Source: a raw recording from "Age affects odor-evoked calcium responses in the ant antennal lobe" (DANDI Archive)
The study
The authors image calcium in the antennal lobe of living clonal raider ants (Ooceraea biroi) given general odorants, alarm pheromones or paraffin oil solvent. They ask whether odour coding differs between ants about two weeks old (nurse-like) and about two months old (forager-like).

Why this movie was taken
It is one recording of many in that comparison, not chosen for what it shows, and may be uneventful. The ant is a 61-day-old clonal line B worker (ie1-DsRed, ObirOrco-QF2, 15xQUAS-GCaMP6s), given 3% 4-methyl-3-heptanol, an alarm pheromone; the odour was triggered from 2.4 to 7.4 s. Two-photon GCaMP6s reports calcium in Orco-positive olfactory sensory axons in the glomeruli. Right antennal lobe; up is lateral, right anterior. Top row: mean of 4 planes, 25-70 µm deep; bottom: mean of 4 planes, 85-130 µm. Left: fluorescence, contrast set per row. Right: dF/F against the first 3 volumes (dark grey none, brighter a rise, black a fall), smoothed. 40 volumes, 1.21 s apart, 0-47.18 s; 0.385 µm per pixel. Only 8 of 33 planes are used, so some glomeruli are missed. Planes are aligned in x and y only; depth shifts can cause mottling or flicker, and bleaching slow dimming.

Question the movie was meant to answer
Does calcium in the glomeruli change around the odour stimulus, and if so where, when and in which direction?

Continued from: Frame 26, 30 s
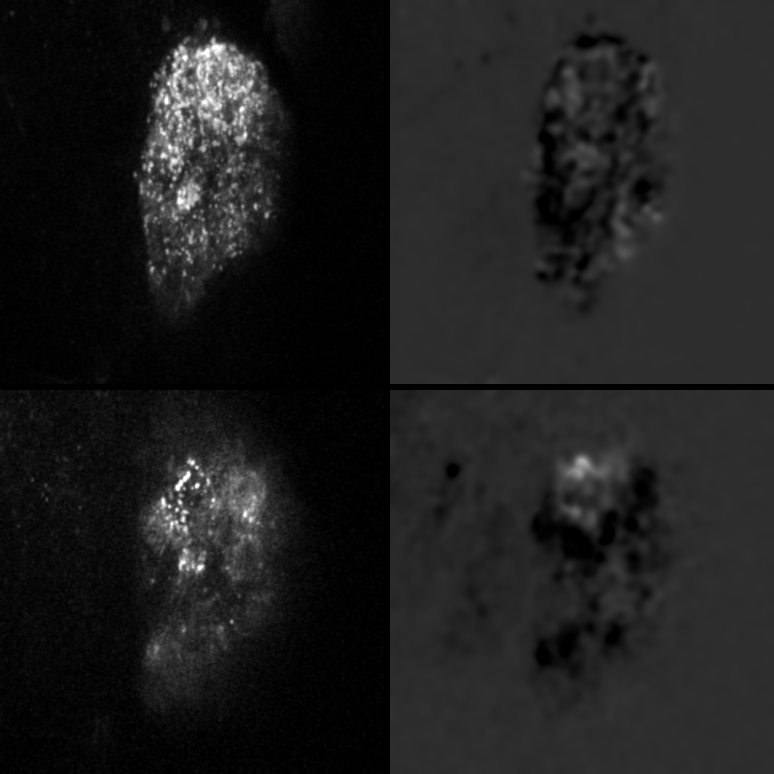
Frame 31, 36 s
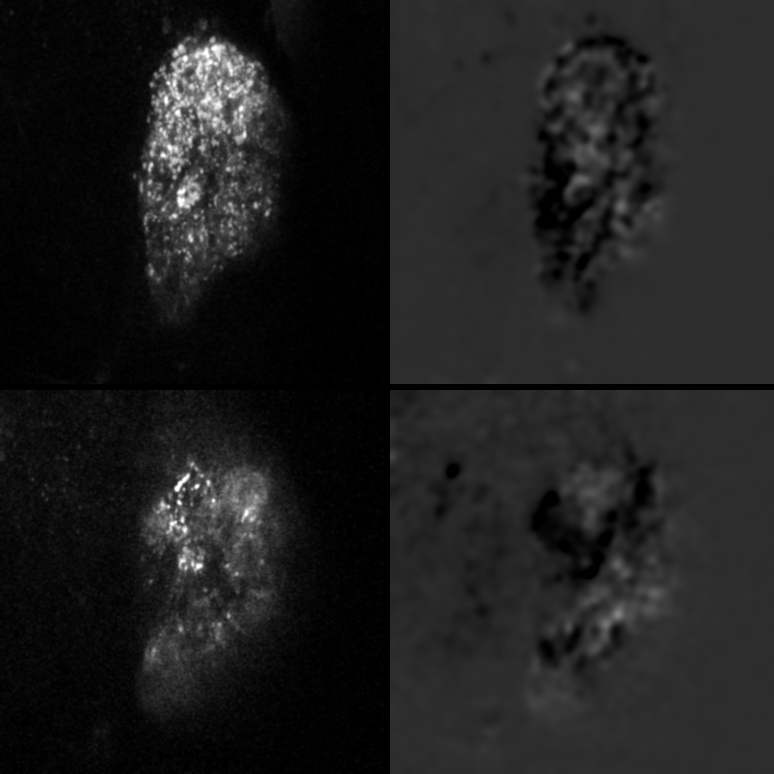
The deep sensory axons now alternate between two patterns, 23 to 29 s after the alarm pheromone ended, which argues against independent firing of individual glomeruli. The dF/F rise at the lateral end of the arc drops at 31 s, partly rebuilds at 33 s, is strong at 34 to 35 s, then drops again at 36 s. Thin streaks across the middle and anteromedial neuropil do roughly the reverse, strongest at 36 s. Tissue rocking between two positions, perhaps through muscle activity or haemolymph pumping, would link these opposite changes. This strengthens the tilt reading of the jump at 30 s, though reciprocal spontaneous activity cannot be excluded. The posterior arc and the small cluster medial to it stay below baseline throughout, the cluster by about a fifth. That exceeds the roughly tenfold-per-cent dimming of the whole deep lobe, about 10%, so lasting displacement has probably added to bleaching.

In the shallow lobe at 36 s, the mottled patch lateral to the compact glomerulus is strong again, and a curved rise touches that glomerulus's lateral and anterior side beside large losses posteriorly, while nearby puncta look smeared. Movement explains this better than calcium entering the whole glomerulus.

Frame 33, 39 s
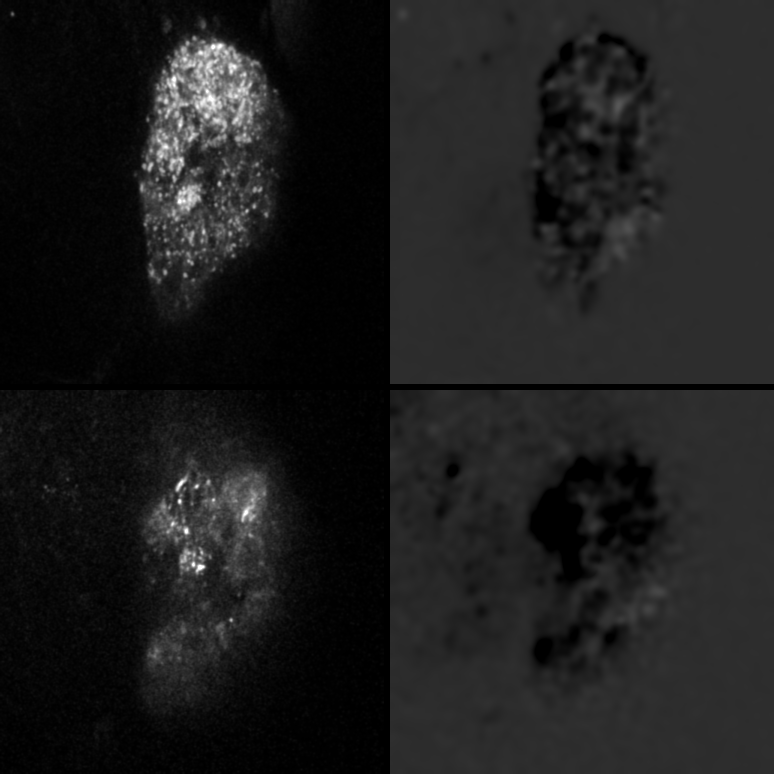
The deep sensory axons leave the two-pattern alternation at 39 s, about 31 s after the alarm pheromone ended. At 38 s the dF/F rise at the lateral end of the arc strengthens while the medial streaks weaken, but one volume later that rise is gone and most of the lateral half falls below baseline, deepest along the posterior arc. The medial streaks do not return in exchange, so the last note's two positions were too simple. The arc's lateral end is now about 30% down, close to its dip at 1 s, and the shallow terminals resemble that pre-odour volume more closely than almost any other. The tissue has probably swung back toward the position it took before any odour.

Bleaching is too slow for this step. Widespread inhibition could lower calcium, but the arc's puncta disappear or change form while the small cluster medial to them brightens slightly and looks rounder, which fits a changed depth better.

The shallow lobe changes in the same volume: a dark gap opens just lateral to the compact glomerulus, its ring-like outline fills in, and the curved rise beside it vanishes. With no matching dF/F rise, the filled look probably reflects a different section through its terminals, not calcium entry.

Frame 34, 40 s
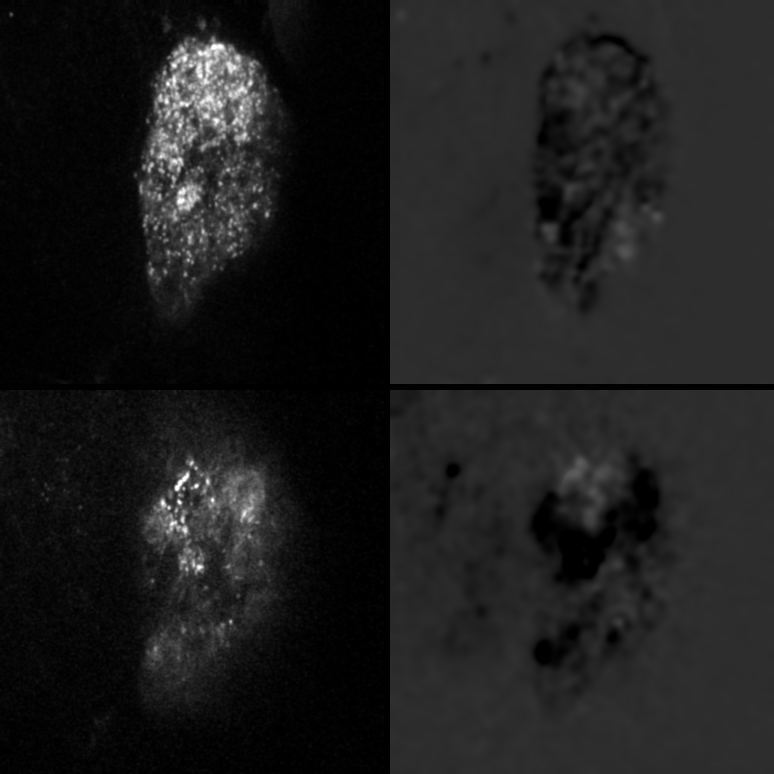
The deep sensory axons largely undo their 39 s change in one volume, about 32 s after the alarm pheromone ended. The lateral end of the arc goes from well below baseline back to a dF/F rise, and its bright puncta reappear as a string. The posterior arc partly recovers, while the small cluster medial to it dims to about a third below baseline. This arc-versus-cluster exchange also occurred at 1 to 2 s, before odour, so it probably reflects the tissue's depth rather than what the ant smelled. Release from inhibition could raise arc calcium this quickly, but would not readily restore the puncta or dim the cluster. The 39 s position was therefore a brief excursion, not a lasting move.

The shallow lobe reverses in the same volume: its widespread loss eases, the gap lateral to the compact glomerulus partly fills, and that glomerulus regains its ring-like outline without a uniform dF/F rise. A faint anteromedial rise remains, too late to be a direct odour response.

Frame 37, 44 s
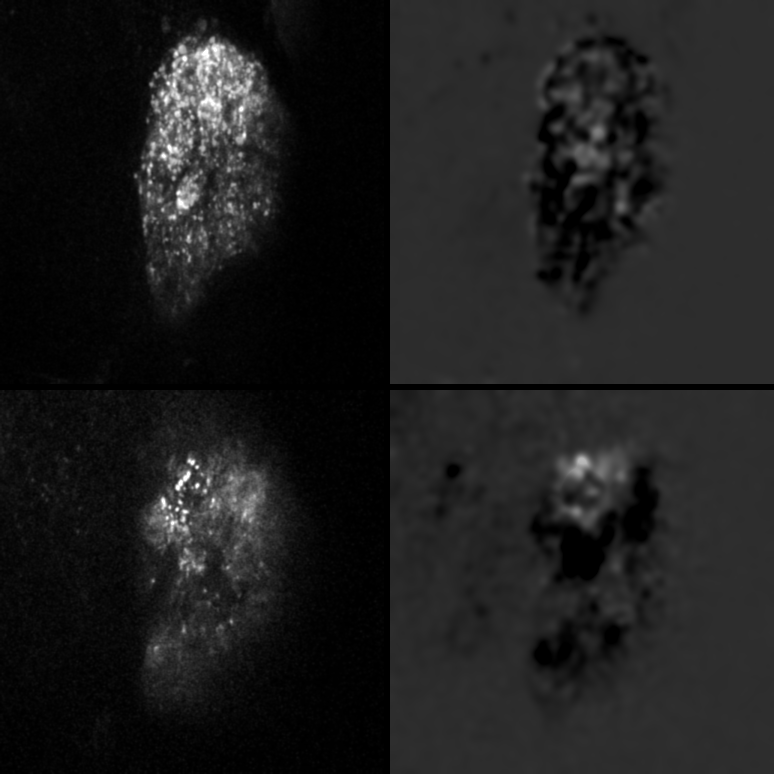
The alarm pheromone has been off for about 36 s, and the sensory axons still show no return to baseline, only more displacement. In the deep planes, the rise at the lateral end of the arc strengthens at 41 s and stays high through 44 s, with its puncta still a bright string, while the small cluster medial to it sinks to about 40% below baseline. Sustained spontaneous firing could hold the arc up, but this is the arc-versus-cluster exchange seen before, and bleaching alone would not dim the cluster several times more than the rest of the deep lobe.

The shallow terminals change separately, with losses spreading from 41 s and deepening sharply at 44 s, when puncta look streaked along the lateral-medial axis. The compact glomerulus stretches laterally, giving a bright rim on its lateral side and a dark medial part, which points to a shift rather than calcium entry. The patch lateral to it strengthens yet again without odour, further weakening its 7 s appearance as a response. Because the deep pattern changes little meanwhile, one rigid tilt of the lobe is too simple; the tissue probably deforms, or moves briefly while the shallow planes are scanned.

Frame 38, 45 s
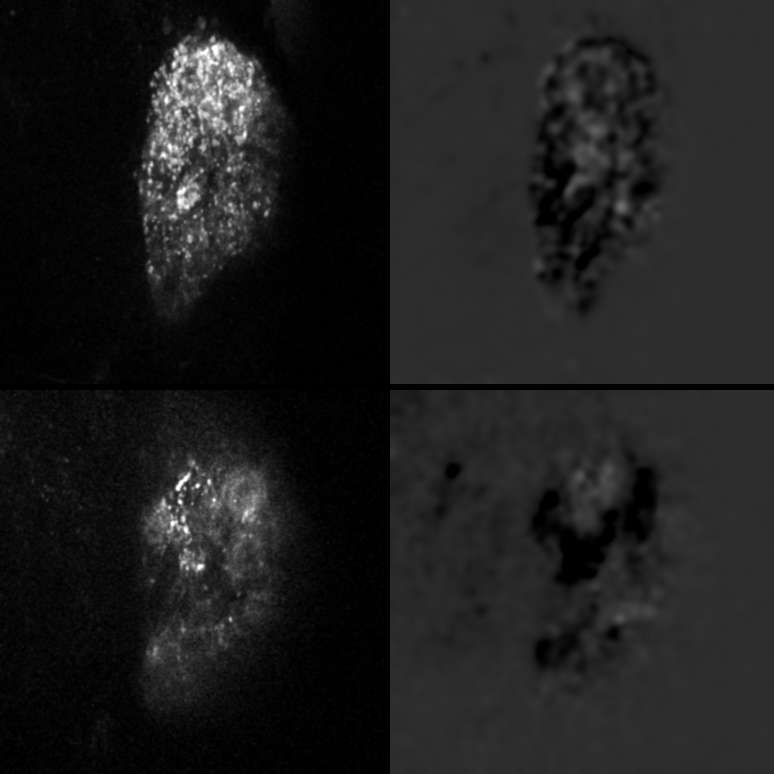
The deep sensory axons weaken again at the lateral end of the arc, now about 38 s after the alarm pheromone ended. The dF/F rise there, high since 41 s, falls from over a third to near baseline in one volume. Meanwhile the small cluster medial to it regains a little signal, from about 40% to 30% below baseline, the anterolateral neuropil shows ring-like outlines again, and a thin anteromedial streak appears. GCaMP6s could decay this fast if firing stopped, but the opposite change in the cluster fits a repeated depth shift better than silencing of one glomerulus. This is only a small version of the exchange at 1 to 2 s and 39 to 40 s: the arc keeps its string of puncta and the cluster stays dim, so the tissue has not gone back to those positions.

The shallow terminals partly recover: puncta look rounder, losses ease, and the compact glomerulus regains its ring-like shape without a uniform rise. The patch lateral to it weakens but persists. Because shallow terminals recover while the deep arc dims, the lobe again probably deforms rather than moving rigidly.

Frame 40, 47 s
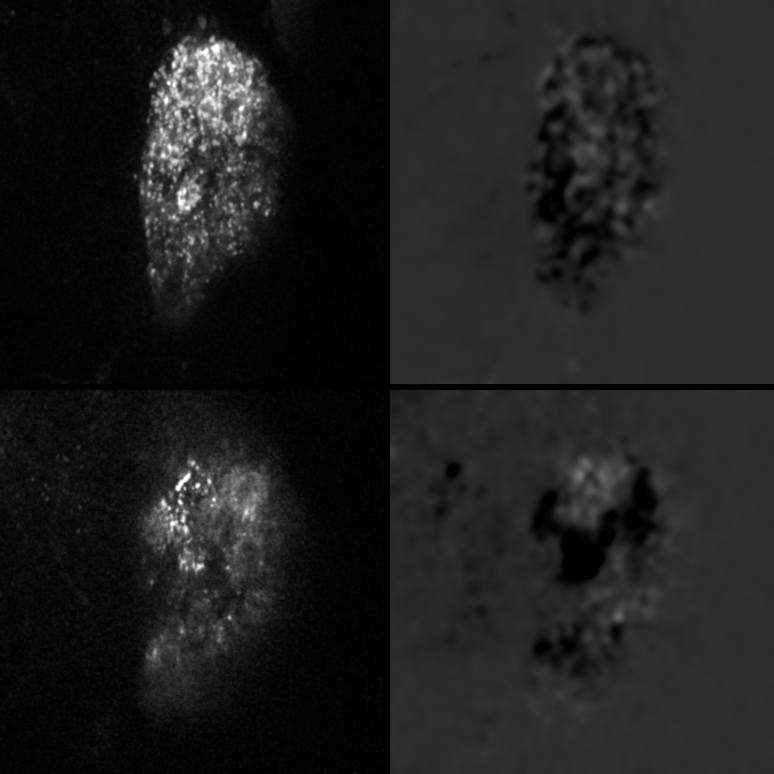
The deep sensory axons end the recording without settling to baseline, almost 40 s after the alarm pheromone switched off. At 46 s, parallel bright and dark dF/F streaks cross the medial neuropil, then break into fine mottling by 47 s. Closely paired gains and losses fit fibres and terminals shifting sideways or in depth better than calcium filling whole glomeruli. The lateral end of the arc partly rebuilds at 47 s, while the small cluster medial to it stays about a third below baseline. The deep lobe as a whole has dimmed only about 10%, so bleaching probably contributes but cannot account for most of the cluster's loss.

In the shallow lobe, losses ease and the patch lateral to the compact glomerulus fades, while that glomerulus keeps its ring-like shape without a uniform rise.

Overall, no glomerulus here shows a convincing rise and decay tied to the odour. The strongest shallow rise, medial to the compact glomerulus at 4 s, had suitable timing but lasted one volume and partly recurred without odour at 29 s. A response could still be hidden by movement or lie in unsampled planes, especially since alarm pheromones activate few glomeruli in this species.

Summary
Olfactory sensory axons carry odour signals from the antenna to glomeruli, where axons sharing a receptor converge. Spikes admit calcium into their terminals and GCaMP6s brightens, so an odour should appear as a set of active glomeruli. Before odour (0 to 2 s), the deep lateral-posterior arc already lost and regained its puncta, probably because tissue moved in depth. After the 2.4 s trigger, brief changes appeared: a small shallow patch rose by two-thirds at 4 s, deep medial streaks at 5 s, and a faint strip on the edge of the compact shallow glomerulus at 5 s. All had faded by 7 s, with odour still on. The arc's lateral end was raised at 6 s, but no more than at 2 s; it grew by 12 s, after odour offset, then fell and rebuilt repeatedly to 47 s. Rearrangements at 30, 39 to 40 and 45 s moved several structures in opposite directions. Losses in the posterior arc, the small cluster medial to it and the anterolateral neuropil lasted longer, probably from displacement plus some bleaching, which dimmed each depth by only about 10%.

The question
The movie answers this only partly. The dF/F changes in both directions, but no glomerulus shows a convincing rise and decay tied to the odour. The best candidate is the patch medial to the compact glomerulus at 4 s, the strongest shallow rise of the movie. It vanished within one volume, however, and the same site rose half as much at 29 s, without odour, when the lobe's rim again darkened. The compact glomerulus stayed within a few per cent of baseline during the odour, and the lateral end of the arc had been just as bright before it. Similar or larger changes occurred before odour (1 to 2 s) and long after (30, 39 to 40, 45 s), and a recording of the same ant given solvent alone changed at least as widely. The sampled planes therefore show no strong, widespread, sustained activation or inhibition. A weak or sparse response could be hidden by movement or lie in unsampled planes, so this is not evidence that the ant failed to detect the pheromone.

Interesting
First, the deep arc and the small cluster medial to it repeatedly exchange brightness (strongly at 1 to 2 and 39 to 40 s, weakly at 45 s), sometimes while shallow terminals change differently. The brain may deform through muscle activity or haemolymph pumping. I am fairly confident of movement, but not of its cause. Registering all 33 planes in three dimensions, with a calcium-insensitive axonal label and video of the body, would test this.

Second, the compact shallow glomerulus stands out at rest and sometimes looks ring-like (47 s), as it also does in the solvent recording. Its sensory terminals may be dense and concentrated at its rim, as in honeybee glomeruli. Confidence is low, because the ring varies with position. High-resolution Orco and synaptic staining would help.

Third, in a second recording of this ant with the same pheromone, a spot about 12 µm anterior to the compact glomerulus also rose from 4 s, more than doubled at 5 s and declined through the odour, though it rose again later without odour. The 4 s patch here lies on the neighbouring medial side. One or two sparse responders could sit there, or the odour could trigger a movement that always displaces this region. Repeated odour and solvent trials, with the whole volume motion-corrected, would separate these.

